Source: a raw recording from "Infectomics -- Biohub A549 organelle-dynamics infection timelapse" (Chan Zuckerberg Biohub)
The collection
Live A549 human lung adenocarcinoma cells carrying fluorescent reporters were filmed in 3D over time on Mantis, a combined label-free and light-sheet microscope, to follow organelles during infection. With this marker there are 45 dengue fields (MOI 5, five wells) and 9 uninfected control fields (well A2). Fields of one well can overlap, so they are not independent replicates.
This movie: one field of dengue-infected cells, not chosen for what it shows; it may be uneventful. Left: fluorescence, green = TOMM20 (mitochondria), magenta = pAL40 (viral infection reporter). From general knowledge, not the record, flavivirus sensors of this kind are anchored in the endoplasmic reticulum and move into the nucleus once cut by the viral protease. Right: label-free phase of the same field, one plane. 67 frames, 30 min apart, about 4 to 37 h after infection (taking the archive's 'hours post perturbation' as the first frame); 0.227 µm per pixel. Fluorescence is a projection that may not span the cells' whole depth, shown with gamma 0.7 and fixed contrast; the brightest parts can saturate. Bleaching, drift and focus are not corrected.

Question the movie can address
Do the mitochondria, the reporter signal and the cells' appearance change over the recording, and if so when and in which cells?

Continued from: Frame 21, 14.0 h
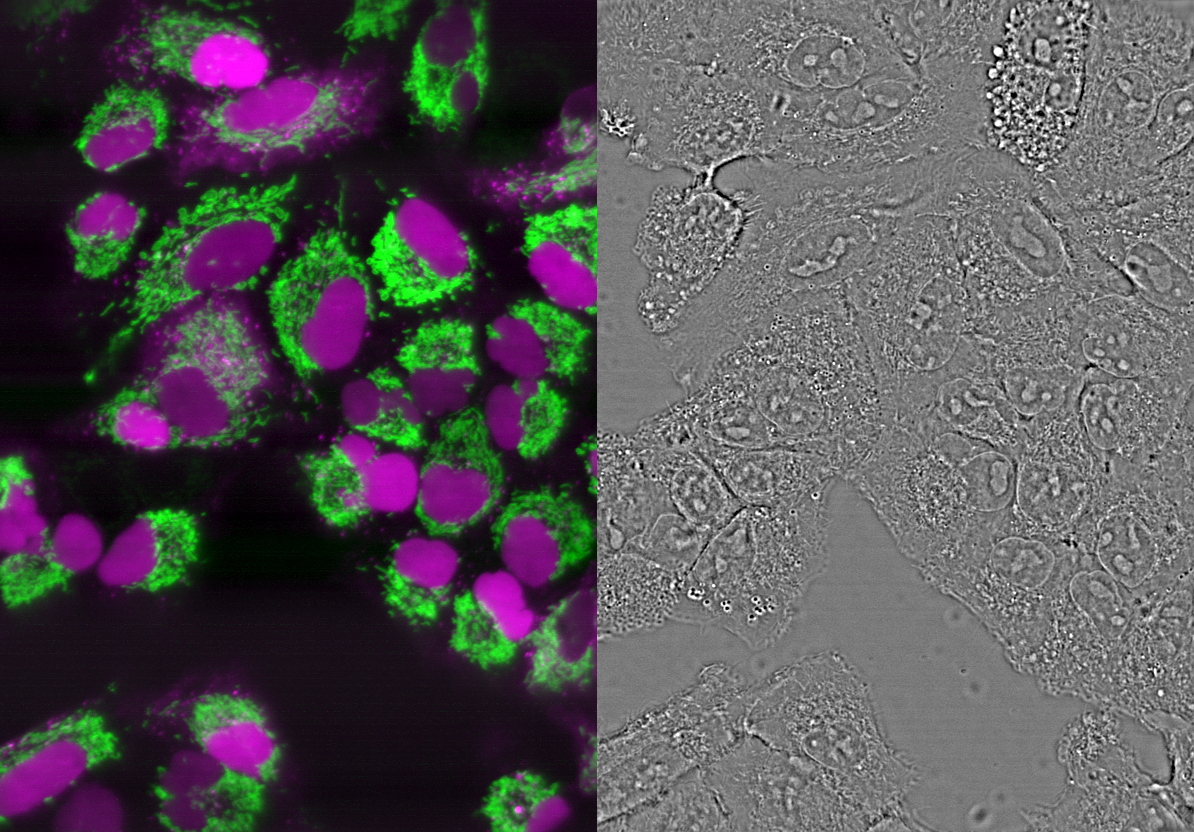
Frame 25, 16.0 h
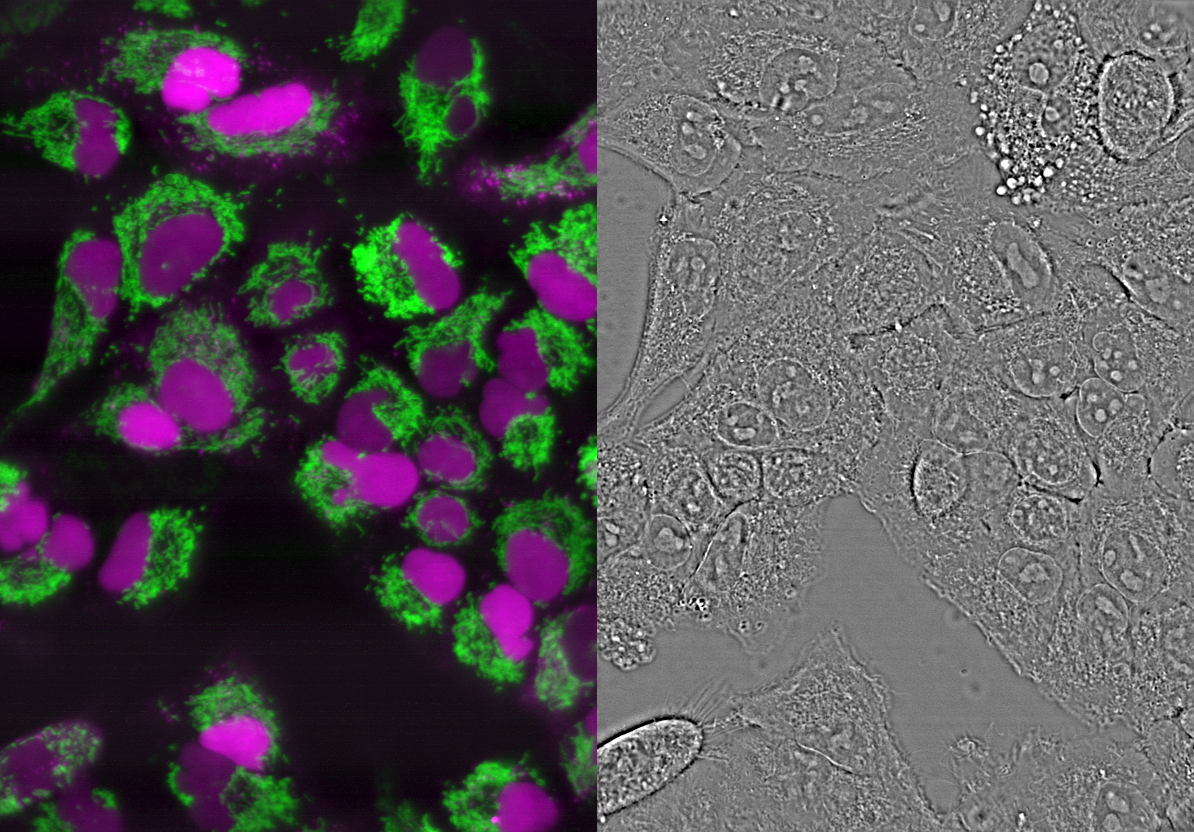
Reporter now moves from cytoplasm to nucleus in cells that do not divide, the pattern protease release predicts and the strongest such evidence so far. In the large cell whose nucleus was faint at 14.0 h, the nucleus brightens stepwise while its hazy, punctate cytoplasmic reporter fades. The lower cell of the top touching pair does the same. Reciprocal loss and gain is hard to explain by higher expression or shifting mitochondria alone.

Division continues in reporter-positive cells. One central cell reaches a metaphase-like plate by 15.0 h, and its larger neighbour to the upper left follows at 15.5 h. Nuclear reporter disperses in both, then returns in paired daughters with short mitochondrial tubules. At the lower left, a third cell rounds up at 16.0 h with depleted nuclear signal, probably entering mitosis.

Some cells visible in phase, including one that rounds at 15.0 h and apparently divides, carry almost no fluorescence, so their infection cannot be judged. Interphase networks remain mostly tubular, without general collapse.

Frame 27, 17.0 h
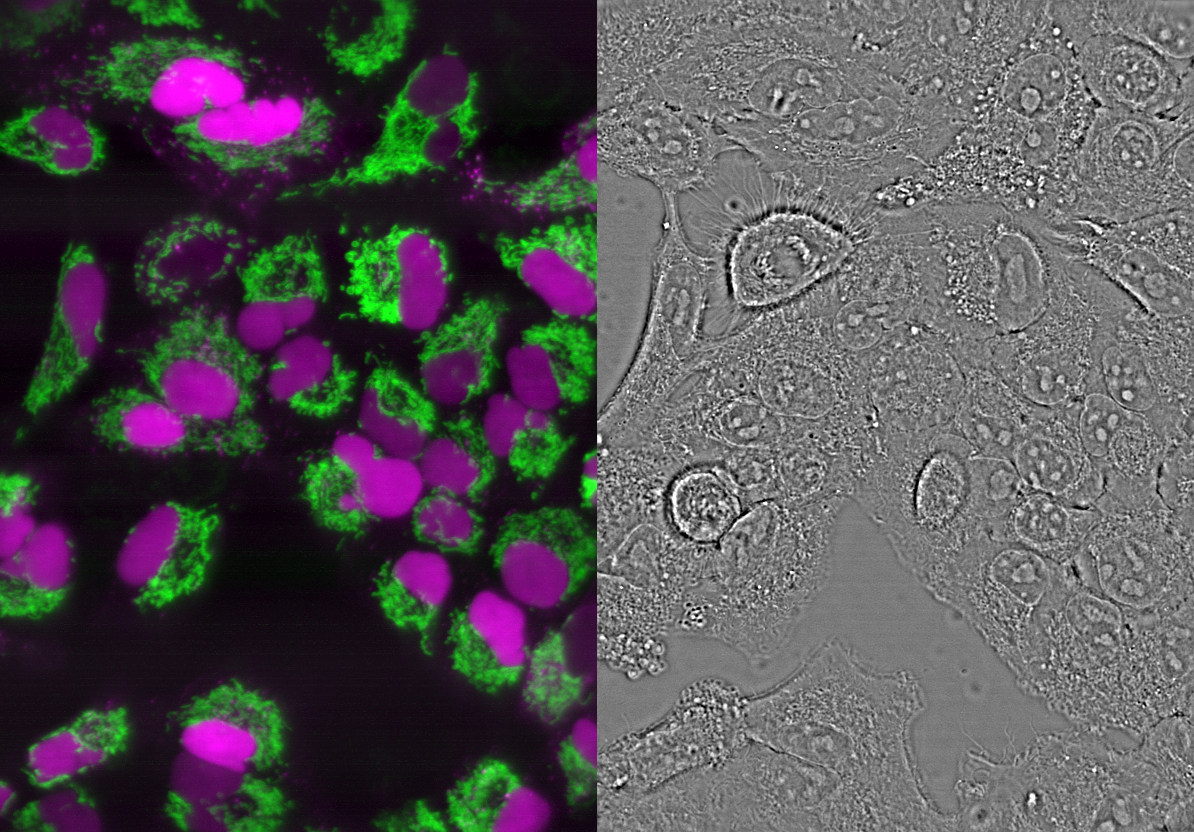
Mitochondrial fragmentation in one cell here accompanies mitosis rather than marking infection damage. The large cell above the recent central daughters already has rings among its tubules at 16.0 h. By 16.5 h its mitochondria are short, rounded and largely ring-like, while the cell is still spread and its nucleus still confines the reporter. At 17.0 h it has rounded, leaving retraction fibres, with two separated chromosome-like bands in phase, depleted nuclear reporter and sparse mitochondrial fragments at its periphery. The bands suggest anaphase, so this is division rather than death, though rounding out of the imaged depth adds to the dimming. In other cells, CDK1 drives mitotic fission through DRP1.

The central daughters' nuclei enlarge and refill with reporter as mitochondria gather to one side. The lower-left mitotic cell is respreading by 17.0 h, with nuclear reporter restored.

The top pair's lower nucleus, already reporter-rich, becomes scalloped, perhaps deformed by surrounding cytoskeleton or organelles; a viral cause is unproven. The vesicle-laden cell extends a mitochondria-filled process again, so its earlier retraction was reversible.

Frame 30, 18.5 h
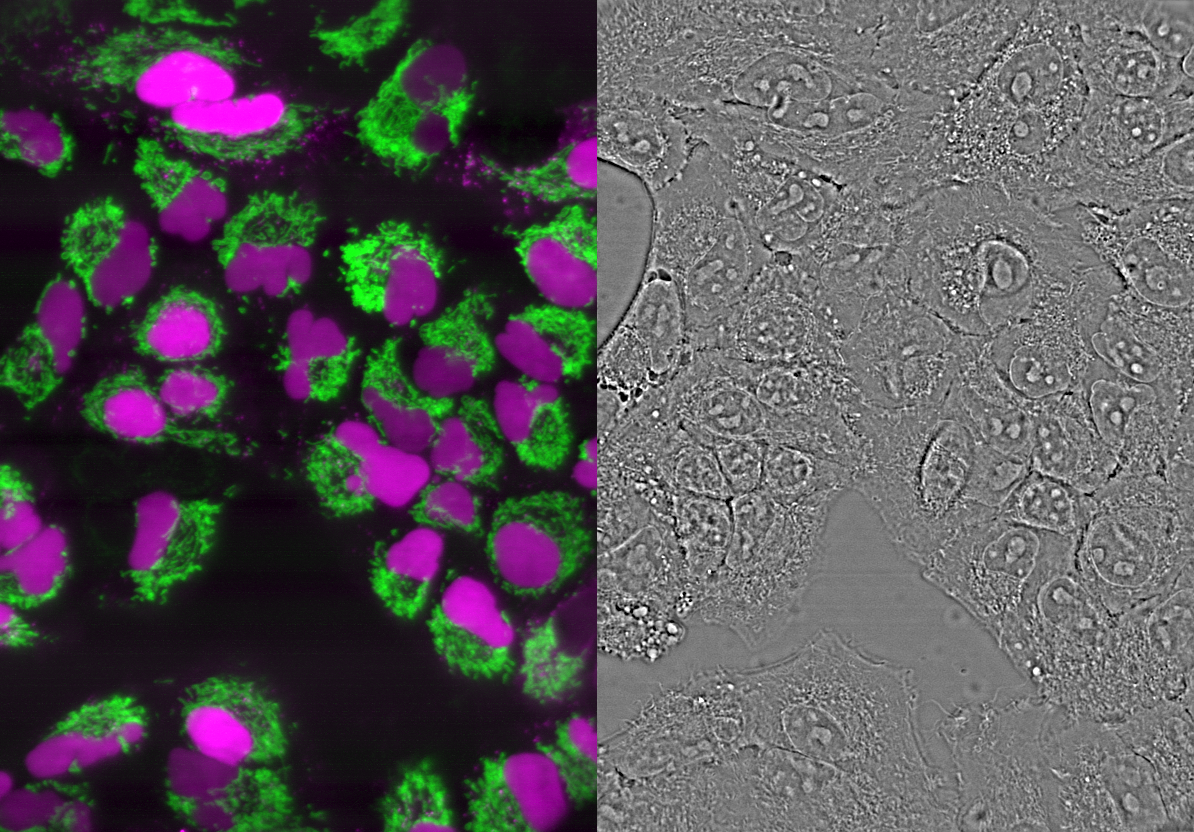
Mitosis now shows directly that the reporter is soluble and actively gathered into nuclei. The large cell beside the bright-nucleus cell at centre-left rounds up by 17.5 h, and its nuclear reporter disperses through the cell. At 18.0 h two daughters lie apart, with reporter still diffuse in their spreading cytoplasm. By 18.5 h it has concentrated in both small nuclei and the cytoplasm has cleared, most simply through nuclear import after envelopes re-form. That fits already-cleaved reporter, but such refilling is not new protease activity.

The neighbouring mitotic cell has become two respreading daughters by 17.5 h, confirming its division. The later divider kept fine, thread-like mitochondria when rounded, so mitotic fragmentation is not uniform.

Several recently divided cells, including both central daughters, develop lobed nuclei beside compact mitochondrial clusters. Centrosomal microtubules or crowded organelles may indent them; a viral cause is unproven. At 18.5 h dark, vacuole-like bodies appear abruptly around the nucleus of a narrow cell at the left margin, beside the open substrate; swollen endosomes or ER are possible. The vesicle-laden cell withdraws its process again, while interphase mitochondria show no general collapse.

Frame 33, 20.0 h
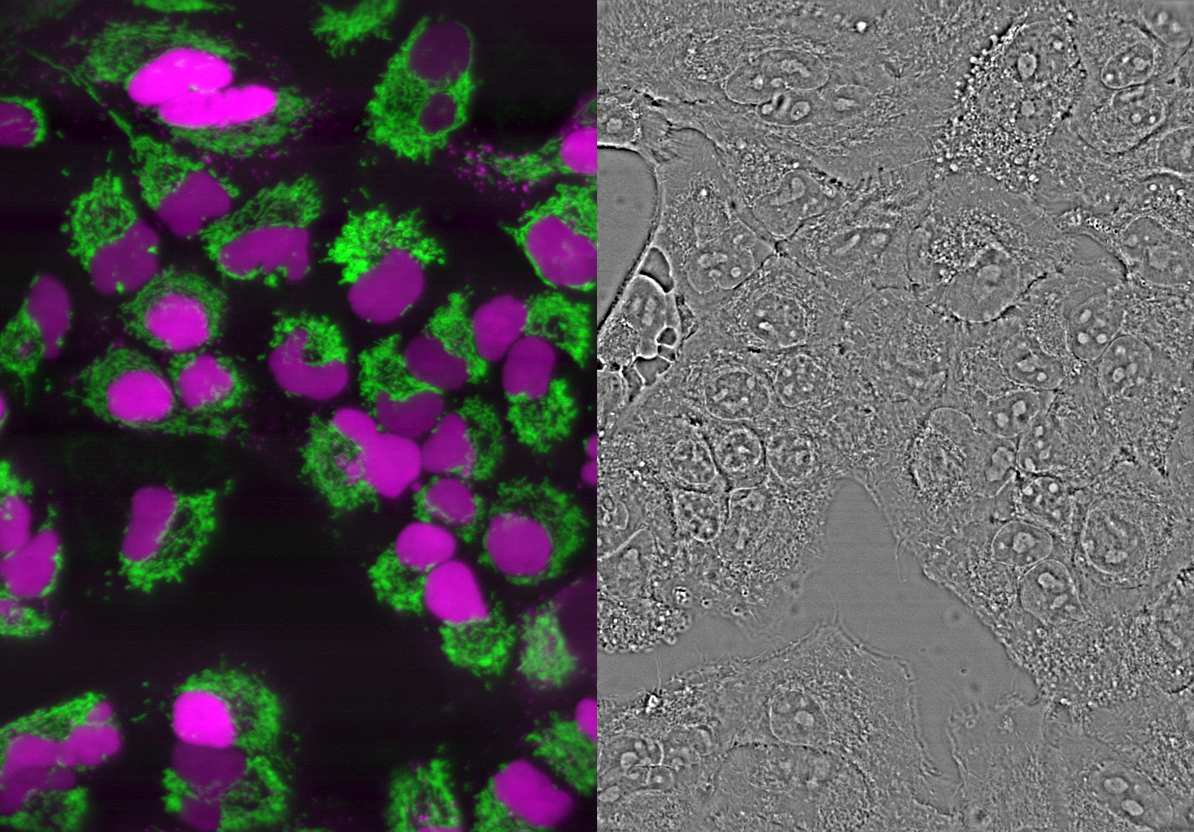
Vacuolation is now the clearest change in a living cell. In the narrow cell at the left margin, the dark bodies that appeared at 18.5 h swell through 19.0–20.0 h into large chambers around the nucleus. Its nucleus stays reporter-positive and its mitochondria form a compact tubular cluster at one end. Swollen ER, endosomes or macropinosomes could each look like this.

Otherwise the cells are mostly in interphase, reshaping nuclei and organelles, and I see no clear new division or fresh cytoplasm-to-nucleus reporter shift. Nuclear lobing looks dynamic rather than steadily worsening. In one central cell the nucleus bends into a horseshoe around its compact mitochondria by 19.5 h. In the upper-central cell, and in the lower of two bright cells beside the open substrate, the lobes smooth out by 20.0 h. That fits pushing by organelles or pulling by microtubules, probably centred on the centrosome, and gives no support to progressive viral damage.

Beside the large bright central nucleus, a small round reporter body persists among the mitochondria. It could be a micronucleus from faulty mitosis or the tip of a nuclear lobe.

The cell with crowded, swollen mitochondria moves its nucleus clear of them. In the reporter-poor granular upper cell, refractile vesicles gather at the margin, yet mitochondria become more visibly tubular, arguing against imminent collapse.

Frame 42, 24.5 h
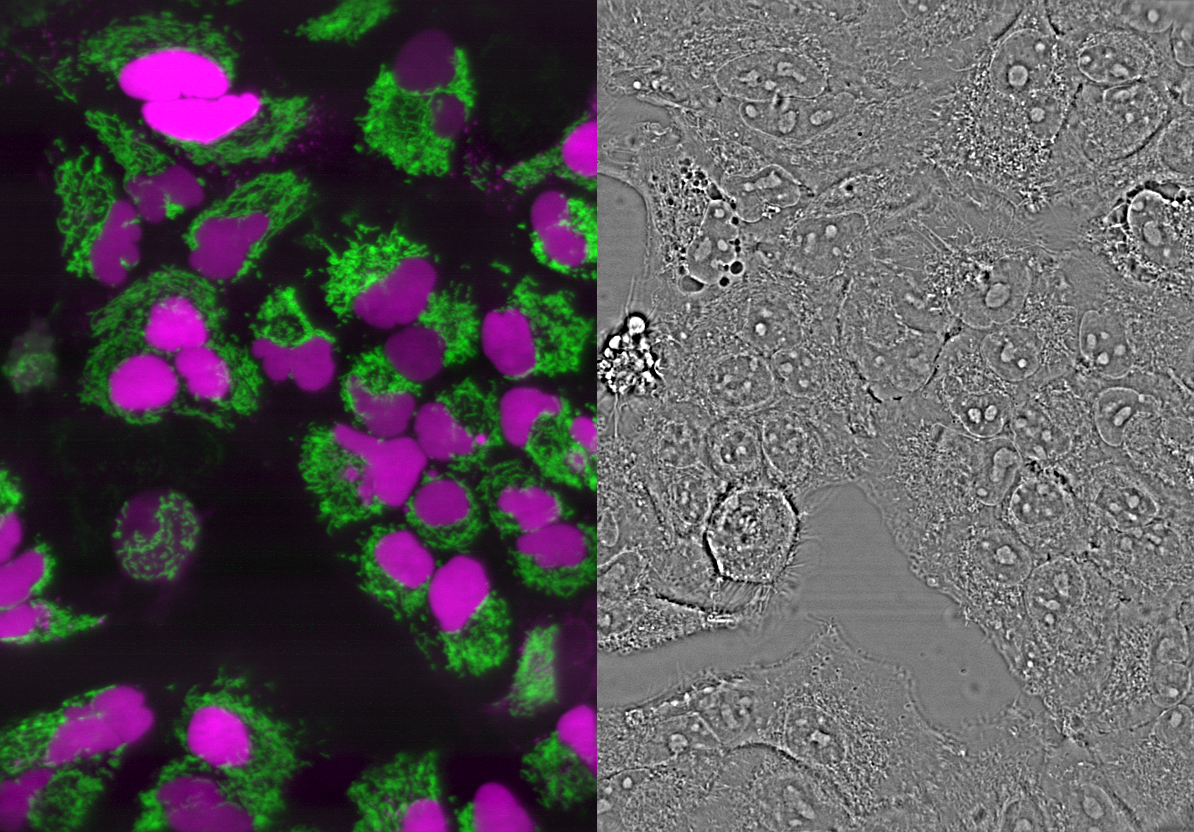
One cell dies in this interval, the clearest death so far. The narrow cell at the left margin, beside the open substrate, first clears its large vacuole-like chambers by 21.0 h and still has a reporter-positive nucleus and tubular mitochondria at 22.5 h. By 23.0 h it has collapsed into a cluster of refractile blebs, its nuclear reporter is gone, and later only hazy TOMM20 remains. The collapse thus takes 30 minutes or less, and the earlier vacuolation was cleared without saving the cell. Apoptosis is likely, with soluble reporter lost or dispersed. Dengue may be the cause, but brighter-nucleus cells survive, so reporter level does not predict death here.

Two other cells develop the same kind of vacuoles. In the right-edge cell a ring of dark bodies appears around the nucleus at 23.0 h, having been absent at 22.5 h; the nucleus keeps its reporter. In the upper-left, similar bodies surround a narrowed nucleus at 24.5 h, yet mitochondria stay tubular.

Division continues: the large reporter-positive cell at the right becomes two rounded daughters at 23.0 h, with nuclei refilled by 24.0 h. At 24.5 h the cell bordering the central gap rounds up on retraction fibres with depleted nuclear reporter and short mitochondria, probably entering mitosis.

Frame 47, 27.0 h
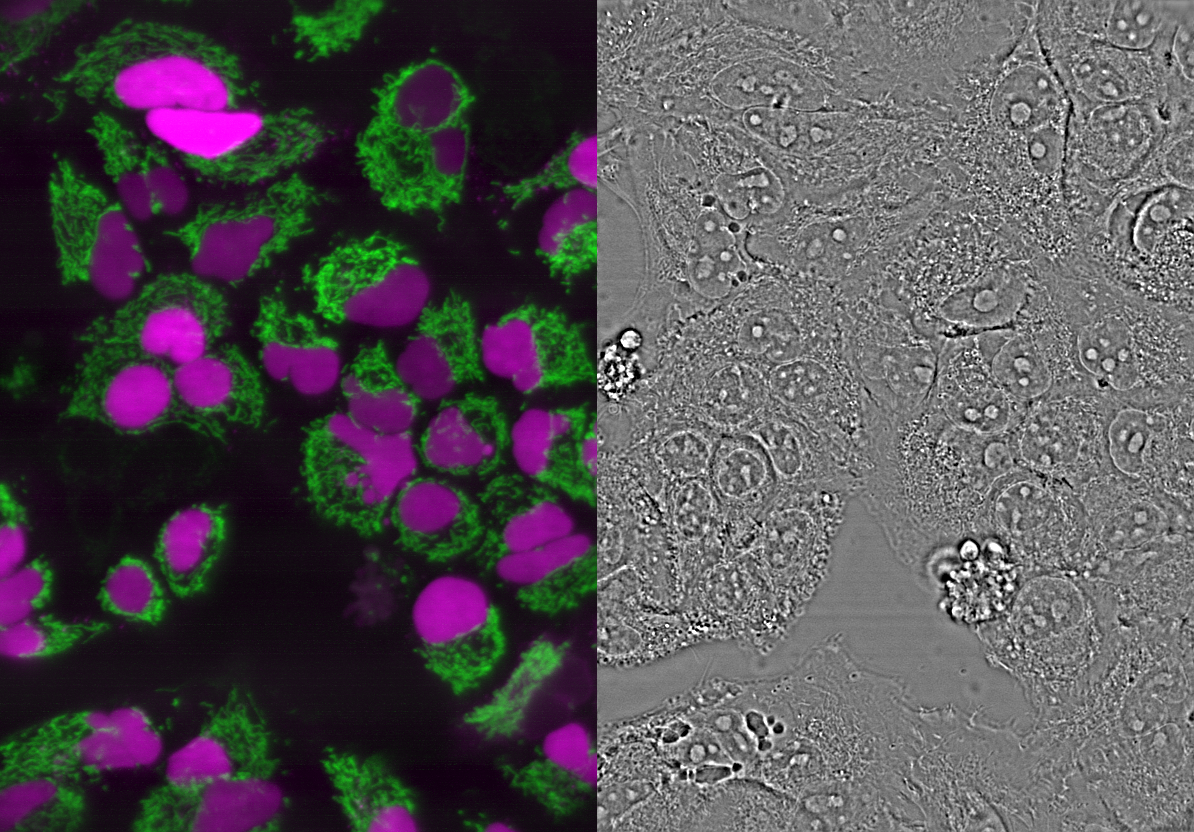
A second cell dies, and quickly. The reporter-positive cell at the right margin of the central gap still has a smooth nucleus and tubular mitochondria at 25.5 h. By 26.0 h it has contracted and begun blebbing, its mitochondria compacted. At 26.5 h it is a refractile cluster with TOMM20 fragments and only a faint reporter haze, as expected when nucleus and membranes fail. Apoptosis is likely and dengue a plausible cause, but its brighter neighbour survives. Mitochondrial collapse here accompanies death, without visible warning half an hour earlier.

Across the gap, the rounded cell confirms its division: a metaphase-like plate at 25.0–25.5 h, two daughters at 26.0 h, then reporter re-imported into both nuclei as they flatten.

The upper-left cell's vacuole-like bodies enlarge until about 26.0 h, then largely clear by 27.0 h, so they do not commit a cell to immediate death. Similar bodies build up from 26.0 h in a lower-left cell whose mitochondria stay tubular; swollen endosomes, ER or macropinosomes are possible.

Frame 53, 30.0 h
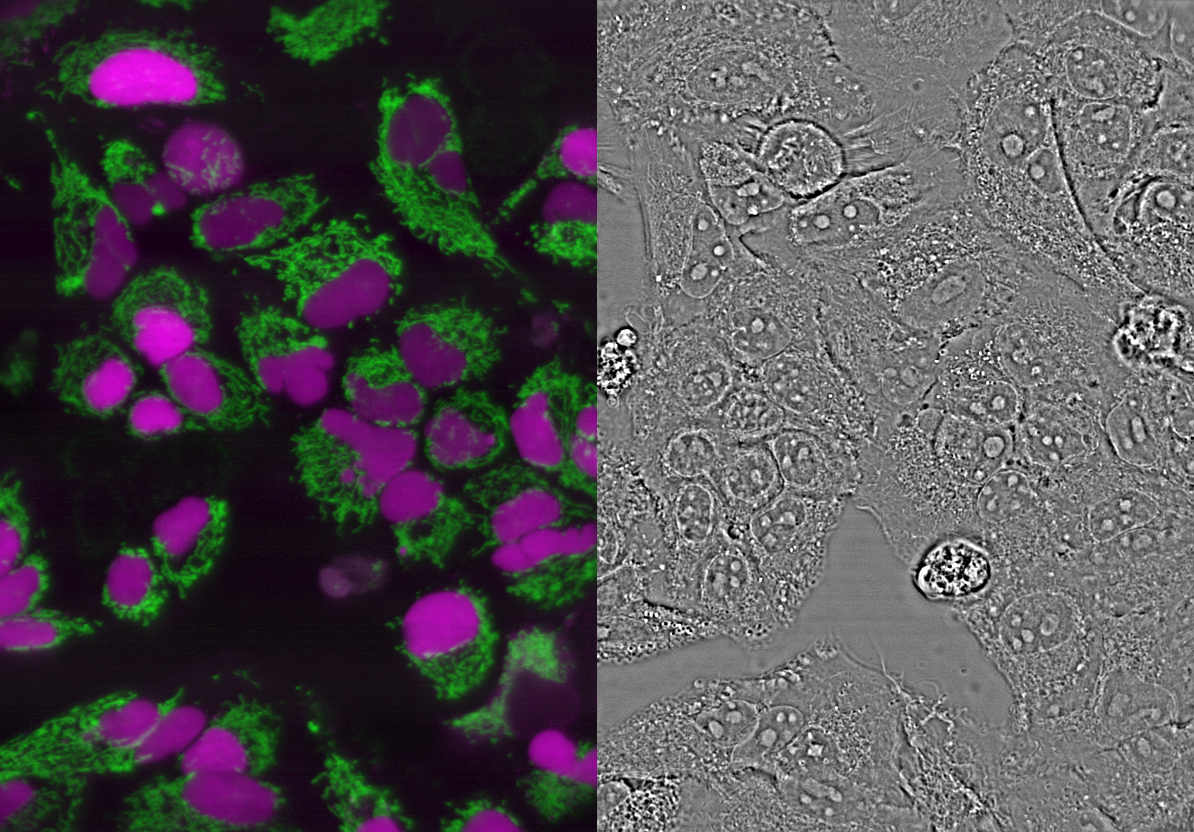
Cell division and cell death run side by side, and the third death is as abrupt as the second. A reporter-positive cell with a lobed nucleus near the right margin keeps its nuclear signal at 28.0 h. By 28.5 h that signal is gone and a refractile bleb cluster lies there, probably after apoptosis. The earlier victim beside the gap compacts into a round remnant with little reporter.

In the left trio, one reporter-rich cell disperses its nuclear signal by 27.5 h, rounds by 28.0 h and becomes two daughters by 28.5 h, both refilled with reporter by 29.0 h. In the top pair, the lower, intensely labelled nucleus compacts by 29.5 h while its mitochondria stay tubular. By 30.0 h this cell has rounded on retraction fibres, with reporter dispersed among thread-like mitochondria. This is probably mitosis, so even strong reporter accumulation does not appear to block entry.

The lower-left cell clears its vacuole-like bodies by 28.5 h. Small dark bodies also gather above the nucleus of the cell just below the top pair from 27.5 to 29.0 h and are gone by 29.5–30.0 h. Such vacuoles therefore come and go within hours. Other interphase networks remain tubular.

